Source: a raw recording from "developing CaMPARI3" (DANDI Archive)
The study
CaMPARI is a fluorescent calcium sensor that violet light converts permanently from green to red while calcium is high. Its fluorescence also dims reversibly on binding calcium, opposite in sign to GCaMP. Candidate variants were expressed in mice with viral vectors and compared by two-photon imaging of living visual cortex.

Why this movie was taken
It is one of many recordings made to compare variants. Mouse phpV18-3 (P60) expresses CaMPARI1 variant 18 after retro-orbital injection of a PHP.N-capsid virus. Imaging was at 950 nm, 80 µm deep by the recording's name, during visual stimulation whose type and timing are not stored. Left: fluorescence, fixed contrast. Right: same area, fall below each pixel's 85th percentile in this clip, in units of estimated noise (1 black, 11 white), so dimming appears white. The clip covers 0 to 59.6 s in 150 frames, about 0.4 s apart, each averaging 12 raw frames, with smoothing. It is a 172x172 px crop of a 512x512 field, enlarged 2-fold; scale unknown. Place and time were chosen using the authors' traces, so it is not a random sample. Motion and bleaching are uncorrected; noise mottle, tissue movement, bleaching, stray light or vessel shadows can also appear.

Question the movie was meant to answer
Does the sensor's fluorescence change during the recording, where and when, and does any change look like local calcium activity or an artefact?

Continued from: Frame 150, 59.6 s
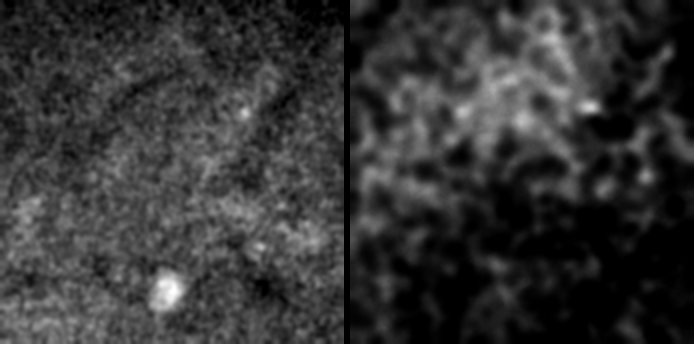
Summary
In superficial visual cortex, CaMPARI fills one bright soma, probably a neuron, and a dense neuropil of axons and dendrites. Calcium entering during activity should bind the sensor's calmodulin and dim it; calcium clearance should restore it.

For the first 36 s the tissue holds still and the whole field shows shallow, irregular dips lasting about a second, which the soma largely shares. The soma dims modestly at about 4 to 9 s and 24 to 29 s and recovers. From 36.8 s it dims again, at first without its neighbours, and at 38.8 s its raw fluorescence is about 8% down against about 2% beside it. It recovers by 40.0 s, later than the neuropil next to it.

From 38.4 s the tissue spreads apart around a region far from the soma, by up to about a seventh of the soma's width at 42 s. The neuropil there loses about a tenth of its raw fluorescence by 41.2 s and never fully recovers. Meanwhile the neuropil near the soma brightens at 40 to 41 s, and the soma becomes up to a quarter brighter than usual until 51.2 s, then falls back to its usual level or slightly below. The main structures stay recognisable throughout, so the plane has not moved far.

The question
Fluorescence clearly changes, but only part of the change could be local calcium activity. The distant neuropil's loss lasts 20 s, spans about half the field, is joined by brightening elsewhere, and starts, peaks and slowly relaxes with the displacement. Tissue deformation with tilt, or shading by a widening vessel, is therefore likelier than calcium; in mouse cortex vessel dilation dims even calcium-insensitive GFP and displaces nearby cells (PMC12119086). The abrupt regional start argues against bleaching alone.

The best local candidate is the soma at 36.8 to 39.6 s. Its loss fills the cell, is strongest at its centre, exceeds and outlasts the neuropil's dip, and matches in size the roughly 10% median response of CaMPARI1 neurons to gratings (PMC9871923). It begins before measurable movement but ends during it, so a small axial shift cannot be excluded. The brief field-wide dips after 40 s, as at 51.6, 53.2 and 57.6 s, ride on the lasting loss and are a separate matter. Without stimulus times, no change can be called a visual response.

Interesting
1. The soma dims most clearly at 38.8 s, then becomes unusually bright. Calcium could explain the dip, and a slight axial shift either or both. A weak oblique loss beside it runs next to a probable dendrite that itself dims little, so dendritic calcium is not shown. Fast volumetric imaging with a calcium-insensitive second label, or simultaneous electrical recording, would separate these.

2. The distant neuropil enters a lasting dim state as the tissue spreads around it. I am confident that the two go together, less so about the cause: a dilating vessel above or near the field would explain both, but the dark band in the plane moves without clearly widening, and tilt could explain the brightening of the other half. A vascular dye, a calcium-insensitive sensor mutant and depth stacks would distinguish these.

3. The whole field dips for about a second at irregular intervals. In two other recordings of this dataset, from other animals, the whole field dims and recovers about every 8 s, perhaps with the stimulus; no such rhythm appears here. Synchronous neuropil calcium, blood absorption or excitation flicker are all possible, and stimulus times with a second, calcium-insensitive colour would decide.

